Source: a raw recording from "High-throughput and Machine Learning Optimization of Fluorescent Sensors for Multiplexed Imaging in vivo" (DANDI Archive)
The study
The project optimizes genetically encoded calcium indicators and asks how well they report neuronal activity in living mice. Neurons in primary visual cortex expressed one green or red sensor, and several fields per mouse were filmed by two-photon microscopy.

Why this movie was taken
It is one of many recordings made to test the sensors, not chosen for its content, and may be uneventful. Mouse C3 (site 1, field 2; depth not clearly given) expresses jRCaMP1b, a red indicator that brightens as calcium rises with firing; excitation 1100 nm. Drifting gratings were shown during the recording, but their times and directions are not in the file. Left: fluorescence in gray, fixed contrast. Right: dF/F of the same field against each pixel's 25th percentile in this clip, from -2.7% (black) to +10.4% (white), smoothed in space and over 3 frames; its fine flickering grain is noise. The clip is an excerpt (raw frames 3288-5087 of 9640), 12 raw frames averaged per frame, about 0.4 s apart, 0 to 59.6 s. Averaging hides faster events. Motion and bleaching are uncorrected. Scale is not recorded; the picture may be rotated or mirrored. No structures are labelled.

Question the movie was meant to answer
Does jRCaMP1b fluorescence change in this field during visual stimulation, and if so, where and when?

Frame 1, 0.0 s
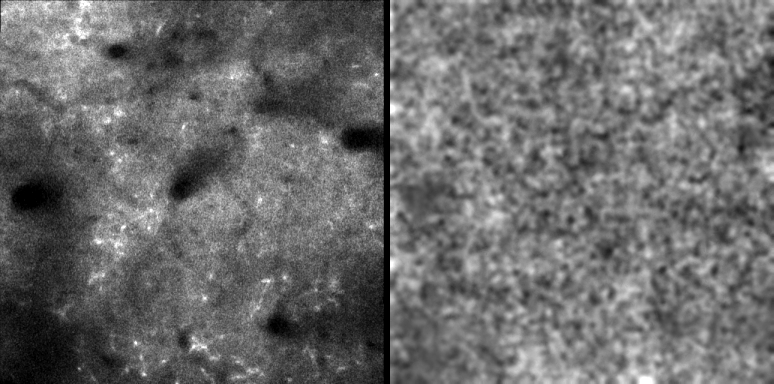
Neurons of mouse primary visual cortex fill this field with jRCaMP1b, mostly as neuropil: a felt of axons and dendrites too fine to resolve, with brighter specks and short threads that are probably individual neurites or boutons, although sensor aggregates or autofluorescent granules could look similar. Blood vessels exclude the sensor and appear as dark ovals and streaks, and the larger ones probably also shade tissue beneath them. Faint rings with dark round centres, hard to see in one frame but clear once frames are averaged, are probably neuron cell bodies. Their nuclei would look dark because this sensor family carries a nuclear export sequence (PMC4846379), so the plane seems to cross cell bodies as well as neurites.

When a neuron fires, calcium enters through voltage-gated channels, binds the sensor's calmodulin domain and brightens the red fluorophore. In mouse V1, jRCaMP1b falls by half in about 0.5 s after a grating ends (PMC4846379), so bursts should survive the 0.4 s averaging better than single spikes. Gratings drive V1 cells according to orientation and direction, and the test is whether their calcium rises above noise here.

At this moment the whole neuropil sits about 3.5% above its clip baseline, so a diffuse calcium elevation may be present, but no cell or process stands out. A small bright spot at one border and a patch beside a vessel at another are ambiguous, since edges are unreliable. Whether a grating is on is unknown.

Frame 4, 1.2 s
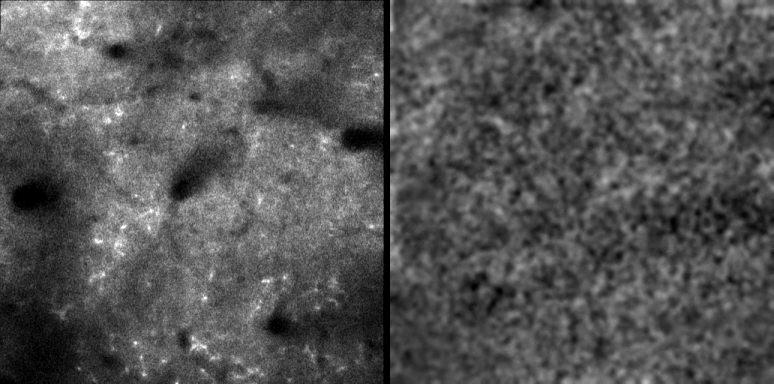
The neuropil as a whole loses about 2% of its jRCaMP1b signal over this second: dF/F sinks from roughly 3.5% to 1.4% above baseline, gradually at first and most clearly by 1.2 s. No single cell body or neurite leads the fall. One reading is that calcium is being pumped and buffered back down in many axons and dendrites after shared activity before the clip; jRCaMP1b's slow release of calcium would fit a decline over about a second. Slight axial movement of the brain, or a rise in light-absorbing blood volume, could also dim the whole field, and one decline cannot separate these. Bleaching alone would be expected to be slower and steadier.

The bright border spot has faded too, and an edge effect remains a plausible cause. The vessels and bright specks keep their arrangement, so large lateral movement is unlikely.

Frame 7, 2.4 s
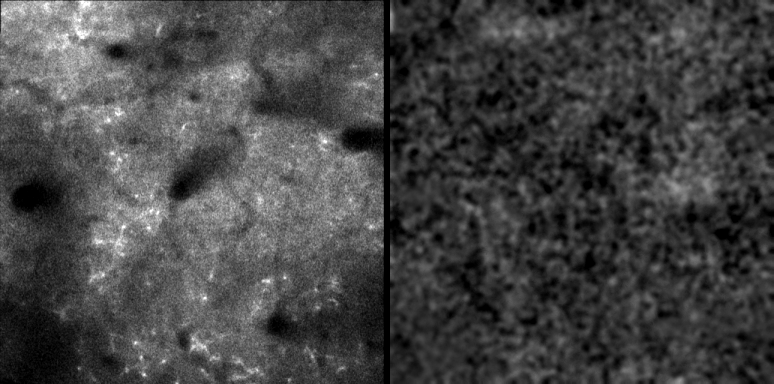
The neuropil keeps losing jRCaMP1b signal, but ever more slowly, and reaches its clip baseline by 2.4 s. Most of the fall came before 1.2 s, and from 1.2 to 2.4 s the field drops from about 1.4% above baseline to just below it. A decline that flattens as it nears rest is what calcium clearance after one shared burst would give, and its pace is plausible beside jRCaMP1b's half-decay of about 0.5 s in V1 (PMC4846379). This strengthens the decay reading without excluding a blood-volume change.

Sideways tissue movement contributes little, because vessels and specks stay in register to far less than a cell's width. A small depth shift is harder to rule out.

The dimming is uneven. A diffuse patch of neuropil below the vessel at one border stays a few percent brighter than its surroundings at 2.0 and 2.4 s. It could be local axonal or dendritic activity, but it could equally be a region that dims less. No cell body responds.

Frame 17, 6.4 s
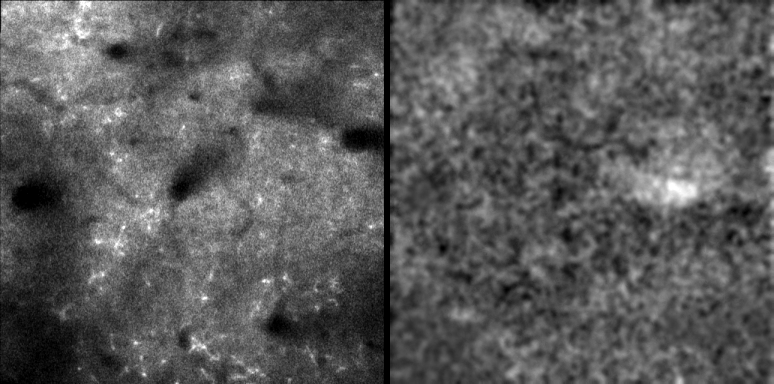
A local territory of neuropil below the border vessel is raising its jRCaMP1b signal, most likely because calcium is building up in axons and dendrites there. The patch that was faint at 2.4 s gains a compact bright focus by 3.2 s. It holds through 3.6 s, broadens by 5.2 s and spreads into a wide halo by 6.4 s, when its core approaches the top of the dF/F range. This weakens my earlier alternative that the patch was merely dimming less.

A climb over about 3 s outlasts a single burst, so repeated or sustained firing seems likelier. The focus could be a dendrite or an out-of-focus cell body, but none is resolved.

The surrounding neuropil stays low until 3.6 s, then recovers a few percent from 4.4 s, so part of the rise is shared with the field. The patch's sharp lower edge against darker tissue leaves room for a depth shift or a vascular contribution. The grating's timing is unknown, so a visual response cannot be claimed.

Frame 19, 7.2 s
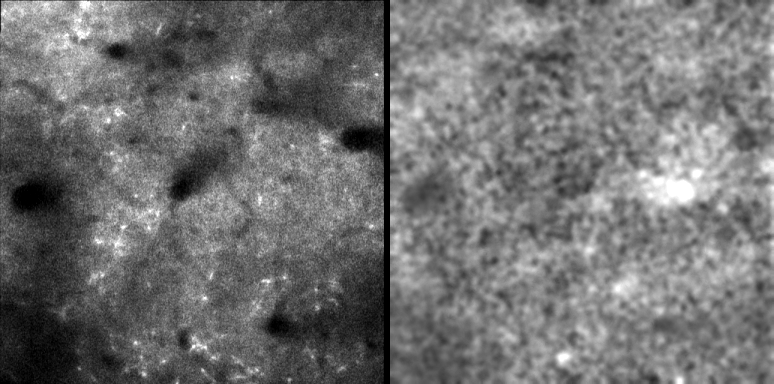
Calcium is probably still building up in the neurites below the border vessel: the compact focus climbs to the top of the dF/F range by 6.8 s and is broader at 7.2 s, with small bright points around it. It stays in place as it grows, without a paired dark flank, which favours calcium entry over sideways movement. The bright territory is at least two cell bodies wide, so it more likely reflects local neuropil, perhaps with several cells, than one soma. The clipped scale hides whether it has peaked.

The wider neuropil also rises by about 2%, at a similar rate over both steps. The tissue below the patch joins in, so the sharp lower edge I noted softens and is weaker evidence for a vascular or depth boundary. A second, fainter focus, in the tissue beside the lower vessel, strengthens over both steps; a spot by the lower cluster of specks is clear only at 7.2 s. Both are about the size of a cell body, and in averaged frames both sites hold a round profile with a dark centre, so they are probably two neurons beginning to respond. Shared firing could explain the broad rise, but so could axial movement or falling blood volume.

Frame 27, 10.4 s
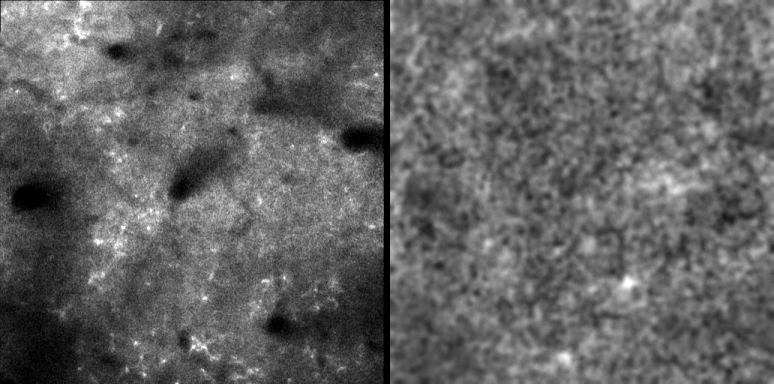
The neurites below the border vessel have probably stopped firing, and their calcium is being pumped out and buffered. The patch is still near the top of the dF/F range at 7.6 s, loses most of its excess by 8.4 s and almost merges with the surrounding neuropil by 8.8 to 9.2 s. A climb over several seconds followed by a fall over about one suggests sustained drive that ended, with clearance at a pace plausible for jRCaMP1b. The patch is faintly above its surroundings again at 10.0 and 10.4 s, too weakly to call a second response.

Three compact foci keep different time. The nearest to the central vessel is bright by 8.4 s and weakens from 10.0 s; the one beside the lower vessel and the one at the lower specks stay bright through 10.0 s and weaken at 10.4 s, having held their calcium up for about 3 s. They are roughly 9 to 14% of the central-to-border vessel distance across and coincide with round profiles with darker centres in averaged fluorescence, so they are probably three cell bodies rather than boutons. They start together during the shared rise, which suggests a common drive, and their fixed positions argue against movement. Without grating times, none of this can be tied firmly to the stimulus.

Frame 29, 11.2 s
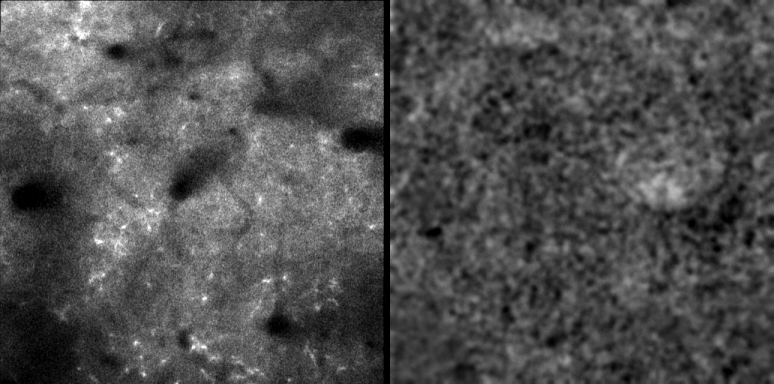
The neuropil below the border vessel holds its jRCaMP1b signal while the tissue around it dims by about 2%, so its calcium is probably still somewhat raised. The faint band at 10.4 s becomes a more compact patch at 10.8 s and a rounded one with a weak halo by 11.2 s. Much of that growing contrast comes from the falling surroundings, and the core stays well below its 6.8 to 7.2 s level, so renewed firing is possible but not established.

The two foci that had outlasted the third fade over the same steps and have almost gone by 11.2 s, as expected if two probable cell bodies stop firing and clear their calcium. They end together with the fall of the wider neuropil, as a drive shared by these cells and the surrounding axons and dendrites would produce.

The thin capillary beside the central vessel keeps the same contrast through the dimming, so nothing here points to a depth shift. The patch's sharp lower edge against dark tissue has returned, which keeps a local vascular contribution possible.

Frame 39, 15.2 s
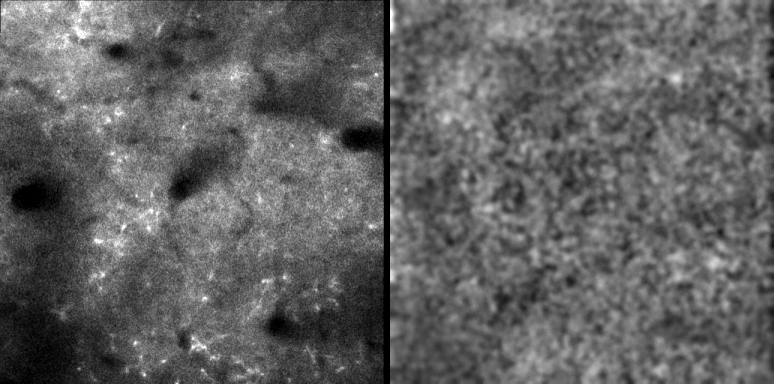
The neurites below the border vessel let their remaining calcium excess go: the patch loses most of its contrast by 12.0 s and is barely distinct at 12.4 s. This makes the renewed firing I considered at 11.2 s brief at most. A broader, weaker elevation occupies the same territory at 13.2 s and merges into the neuropil by 14.4 s, too slight to call a second response.

The whole neuropil then brightens by about 2% between 14.4 and 15.2 s, faster than it had changed since 12.0 s and about 8 s after the previous shared rise began. Shared input to many axons and dendrites, from a grating or a change in arousal, could do this, but no cell body or neurite clearly leads it. Sideways movement explains it poorly: the bright and dark strips at opposite borders are confined to the outermost rim, while vessels and specks inside stay in register, and the capillary beside the central vessel keeps its contrast. A small depth change or falling blood volume remains possible.

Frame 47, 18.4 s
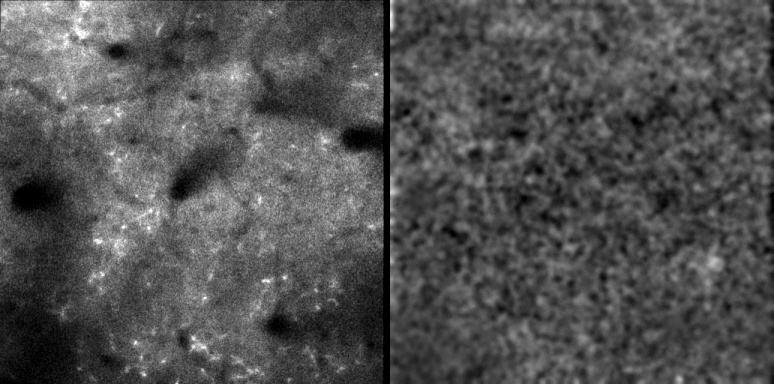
A single neuron between the border vessel and the lower vessel probably fires for about 3 s. Its compact focus is a weak bright spot at 15.2 to 15.6 s, is distinct by 16.4 s, reaches the top of the dF/F range at 17.2 s, and is weak and diffuse by 18.4 s. It is about the size of a cell body and overlaps an oval profile with a dark centre in averaged fluorescence, so a soma is likelier than a bouton. It stays in place without a dark flank, and it keeps growing while the field is steady or slightly falling, so calcium entry then clearance explains it better than movement. It begins with the shared rise but outgrows it. It lies several cell widths from the territory active around 7 s, so it is a different source.

The wider neuropil holds its raised level until about 16.8 s, then clearly dims by 18.0 s and further by 18.4 s. Shared calcium clearance after common input fits this. The capillary beside the central vessel does not change contrast as the tissue dims, so a depth shift gains no support.

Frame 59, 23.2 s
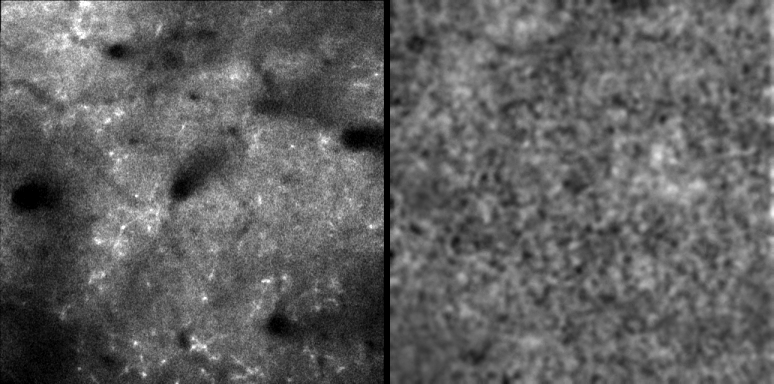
The neuropil falls to a quiet low and then brightens again as a whole, with local sites probably adding their own calcium rise. The compact focus from 17 s has gone by 19.2 s, as expected once firing stops and calcium is cleared. The wider tissue keeps dimming and stays near its clip baseline from about 20.0 to 21.6 s, recovers slightly by 22.4 s, then rises by about 2% by 23.2 s. This is the third shared rise, again about 8 s after the last. A few small foci between the central and border vessels, within a diffuse halo, exceed that rise. They lie nearer the central vessel than the 17 s focus, so they are different cells or neurites, and have yet to persist.

Shared visual input or arousal could drive the broad rise, and its regular return favours a periodic drive over random drift. The border beyond the foci brightens from 22.4 s, but the tissue inside stays in register and the capillary beside the central vessel keeps its contrast, so displacement is a weak explanation. Slow vessel oscillation could also be periodic.

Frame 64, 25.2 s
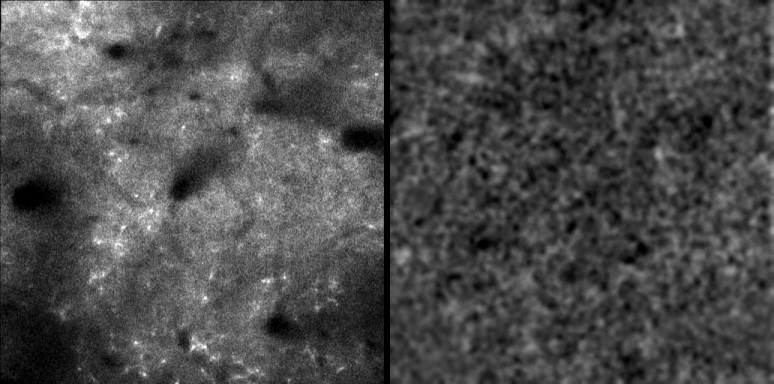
A single neuron between the central and border vessels probably fires and then clears its calcium. One of the foci there now persists: it strengthens at 23.6 s, saturates dF/F at 24.0 to 24.4 s, weakens at 24.8 s and is only a faint spot by 25.2 s. Without smoothing it rises by more than 15% over its surroundings, several times the neuropil's swing. It stays fixed, without a dark flank, and remains bright while its halo fades, so movement explains it poorly. Its round shape matches the width of the ring-like profiles in this field, so a cell body, or a thick dendrite crossing the plane, fits better than a bouton, although its own ring is not distinct. A weaker focus nearby, toward the dark vessel shadow, also lasts from 23.6 to 24.8 s and could be a branch of the same cell or a separate one.

The wider neuropil stays raised to about 24.4 s, slips by 24.8 s and falls most by 25.2 s. Shared calcium clearance or a depth shift could cause this; the focus is better evidence of activity, though not of a visual response.

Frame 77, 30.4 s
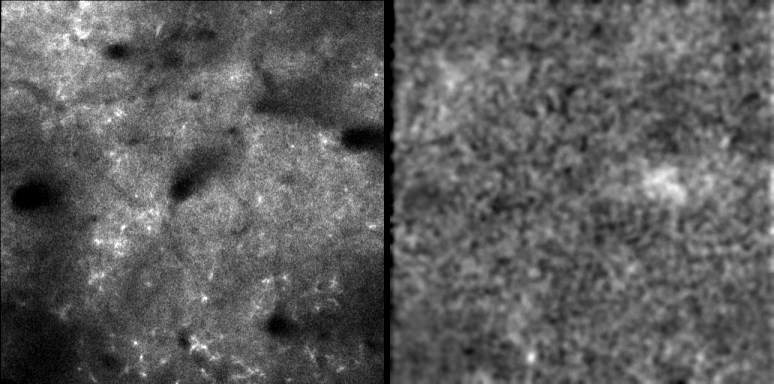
Neurites below the border vessel are probably firing again, with calcium building up for more than two seconds. The neuropil first sinks to a quiet low at 26.0 to 26.8 s, probably as calcium clears. A weak focus stands out by 28.0 s while the rest is still dim, strengthens through 28.8 and 29.6 s, and by 30.4 s has spread toward the central vessel into a broad, irregular patch. It occupies the same territory that was active around 7 s. As then, it leads the shared rise by about 3 s, so this patch does not simply follow the field-wide rhythm; local or spontaneous activity, perhaps recruitment of neighbouring branches, is likelier.

The wider neuropil brightens gradually from 28.4 s and fastest around 30.4 s, joined by a weaker patch in the opposite part of the field. A ragged dark field border from 28.0 s is confined to the outermost rim, and the vessels and specks inside stay in register, so sideways movement is not behind the rise. A bright dot among the lower specks at 30.4 s is unexplained. Visual drive remains unproven.

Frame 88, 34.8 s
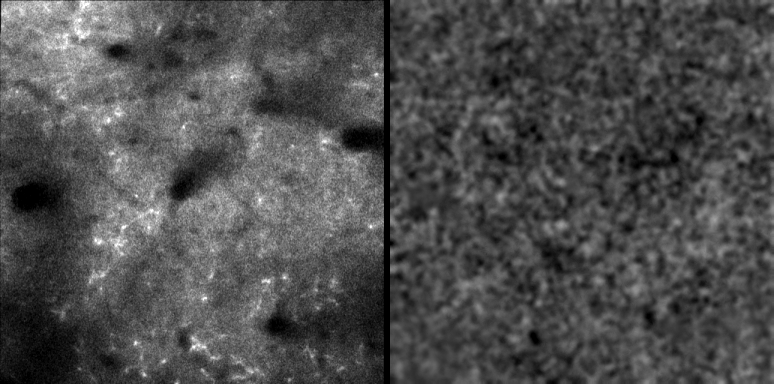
The neurites below the border vessel probably stop firing and clear their calcium. Their broad patch narrows to a compact bright focus at 31.2 s, spreads into a weaker band reaching toward the central vessel at 32.0 s, fades through 33.2 s and is gone by 34.0 s. This slower fade than at 7.6 to 8.8 s suggests that firing tapered off, or that neighbouring branches stopped at different times. A small cluster across the central vessel stands out at 32.0 s and fades by 34.0 s, possibly separate cells or neurites sharing the same input.

The wider neuropil is bright at 31.2 to 32.0 s, then dims, dropping most from 33.2 to 34.8 s. By then the formerly active territory is no brighter than its surroundings, and partly darker. Shared calcium clearance fits a bright phase of about 4 s that ends and decays. Blood volume rising after activity could contribute, but no vessel visibly widens, and the vessels and specks stay in register, so sideways displacement does not explain the fall.

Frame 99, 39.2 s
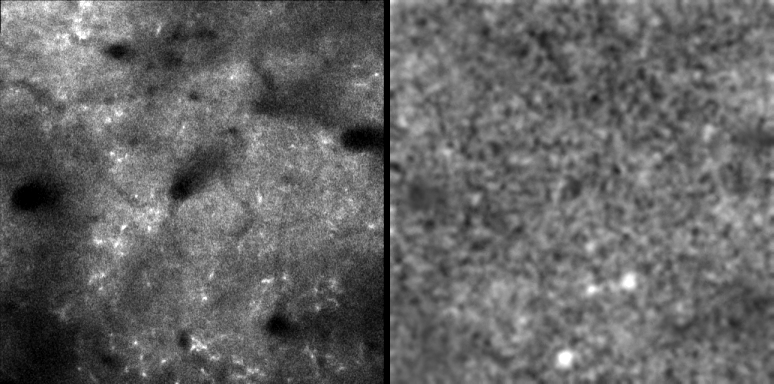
Three neurons or neurites, spread from the tissue beside the lower vessel to the lower cluster of specks, probably begin firing as the neuropil leaves a long quiet period. The one at the lower cluster is faint at 38.4 s; by 39.2 s all three stand well above the wider tissue. The two strongest are at the same places as the foci that stayed bright from about 7 to 10.5 s, are the size of cell bodies, and overlie round profiles with dark centres in averaged fluorescence. They are therefore probably the same two neurons responding again after about 32 s of silence. The third, smaller focus lies between them and the central vessel. All lack dark flanks and do not sit on the brightest specks, so calcium entry explains them better than sideways movement. Their near-synchrony suggests shared input to several cells.

The neuropil stays near its clip baseline to 37.6 s, with only a weak elevation below the border vessel narrowing to a faint spot at 36.8 to 37.6 s, then brightens by about 3%, mostly after 38.4 s. The vessel interiors lag behind, so the signal comes mainly from sensor-bearing tissue. This shared rise again starts about 8 s after the last. A small depth shift cannot be excluded. Visual drive remains unproven.

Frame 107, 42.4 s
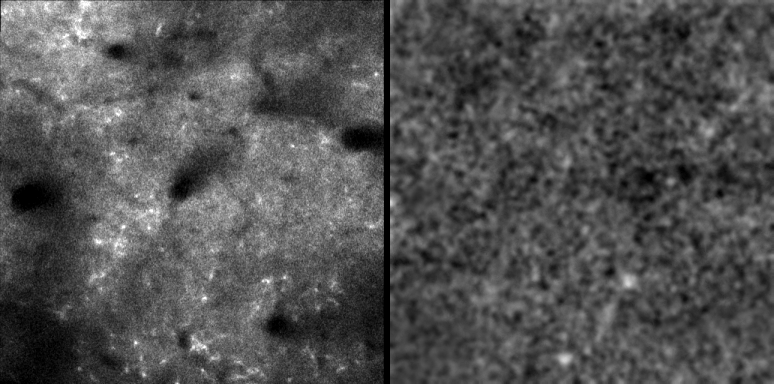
The neurons beside the lower vessel and at the lower cluster probably keep firing for about 1.5 s, clear their calcium, then begin a second response. The three foci from 39.2 s persist at 39.6 s, and a fourth brightens nearer the central vessel, at the place that was also active around 8 s. Thus the same trio seen at 7 to 10 s is active again. The small third focus has gone by 40.4 s, while the other two stay well above their surroundings at 40.4 s and lose most of their excess by 41.2 s; the fourth fades over the same steps. A fall of about a second suits jRCaMP1b, though the 3-frame smoothing blurs its timing.

The two strongest sites reappear together at 42.0 s and strengthen slightly by 42.4 s. Their paired return, without the other two, suggests shared input to two similarly tuned cells. A faint oblique streak near them at 42.4 s could be a connecting process, but is barely above noise.

The wider neuropil dims throughout, most where the territory below the border vessel was active. Calcium clearance, depth shift or blood volume could contribute, but the paired return opposes this trend. No grating times are available to link it to vision.

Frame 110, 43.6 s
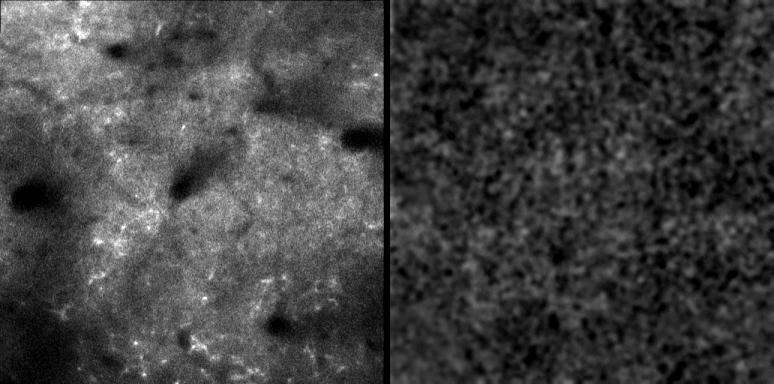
The two probable neurons beside the lower vessel and at the lower cluster stop firing, and their calcium is pumped out and buffered. Both foci weaken together at 42.8 s and are lost in the surrounding neuropil by 43.2 s. They had also risen and fallen almost together between 7 and 11 s, so shared input or similar tuning is more likely than coincidence; being separate cell-sized sites, they need not be branches of one cell. The oblique streak I raised as a possible connecting process is barely traceable at 42.8 s and then gone, so it remains unsupported.

The whole neuropil also loses about 1.5% of its jRCaMP1b signal, most clearly between 42.4 and 43.2 s, and ends near its clip baseline with no active site standing out. Shared calcium clearance fits this. The capillary beside the central vessel keeps its usual contrast and the tissue stays in register, so a depth shift is not evident, although a small one cannot be excluded.

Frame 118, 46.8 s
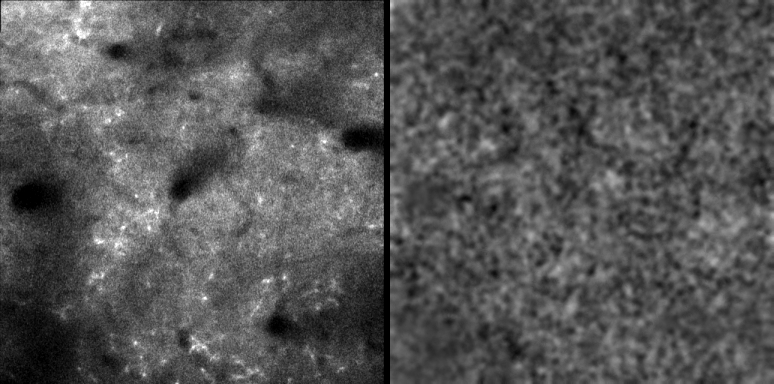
The neuropil rests near its jRCaMP1b baseline for about two seconds, then brightens as a whole, as it would if shared input raised calcium in many axons and dendrites at once. It stays low through 45.6 s, is clearly brighter by 46.4 s and has gained about 2% by 46.8 s. The vessel at the border opposite the territory active around 7 s lags behind, so the gain follows sensor-bearing tissue. The steep rises have now come near 7, 15, 23, 31, 39 and 47 s. Such an even 8 s spacing is hard to explain by brain movement and matches this laboratory's published trial of 4 s grey and 4 s grating (PMC4846379), so visual drive becomes more plausible, though the stimulus record is missing.

A small focus beside the central vessel, toward the border vessel, stands slightly above this rise at 46.4 and 46.8 s. It may be a neurite starting to fire, but it is weak. The territory below the border vessel regains only a diffuse patch at 46.8 s; a smudge there at 44.8 to 45.2 s did not last.

A depth shift is not supported, since the capillary beside the central vessel keeps its contrast. Slow vascular oscillation remains an alternative.

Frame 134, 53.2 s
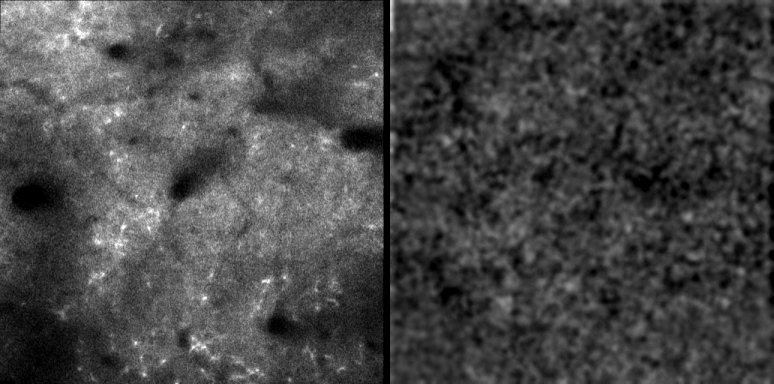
The neuropil's shared jRCaMP1b rise peaks and then reverses, as it would if common input to many axons and dendrites ended and their calcium was cleared. The signal is broadly raised at 48.0 and 48.8 s, is already slipping by 50.0 s, drops most by 51.2 s and stays near baseline through 53.2 s, so the bright phase lasts about 4 s.

The rise is uneven. Tissue between the central and border vessels is relatively dark at 48.0 s, and the weak focus I flagged beside the central vessel has gone, so it was not sustained firing. At 48.8 s two small foci brighten between the border vessel and the lower vessel and are lost by 50.0 s. One lies where the 17 s focus was, so the same neuron probably responds again, more weakly, about 32 s later; the other, nearer the border vessel, is new. Neither lies in the territory below the border vessel that was active around 7 and 30 s. A fainter focus across the central vessel is present at 48.8 and 50.0 s; neuropil on that side also dims later, so the decline is not perfectly uniform.

Opposite borders turn bright and dark by 52.0 s, but only at the outermost rim, while the tissue inside stays in register, so displacement does not explain the dimming.

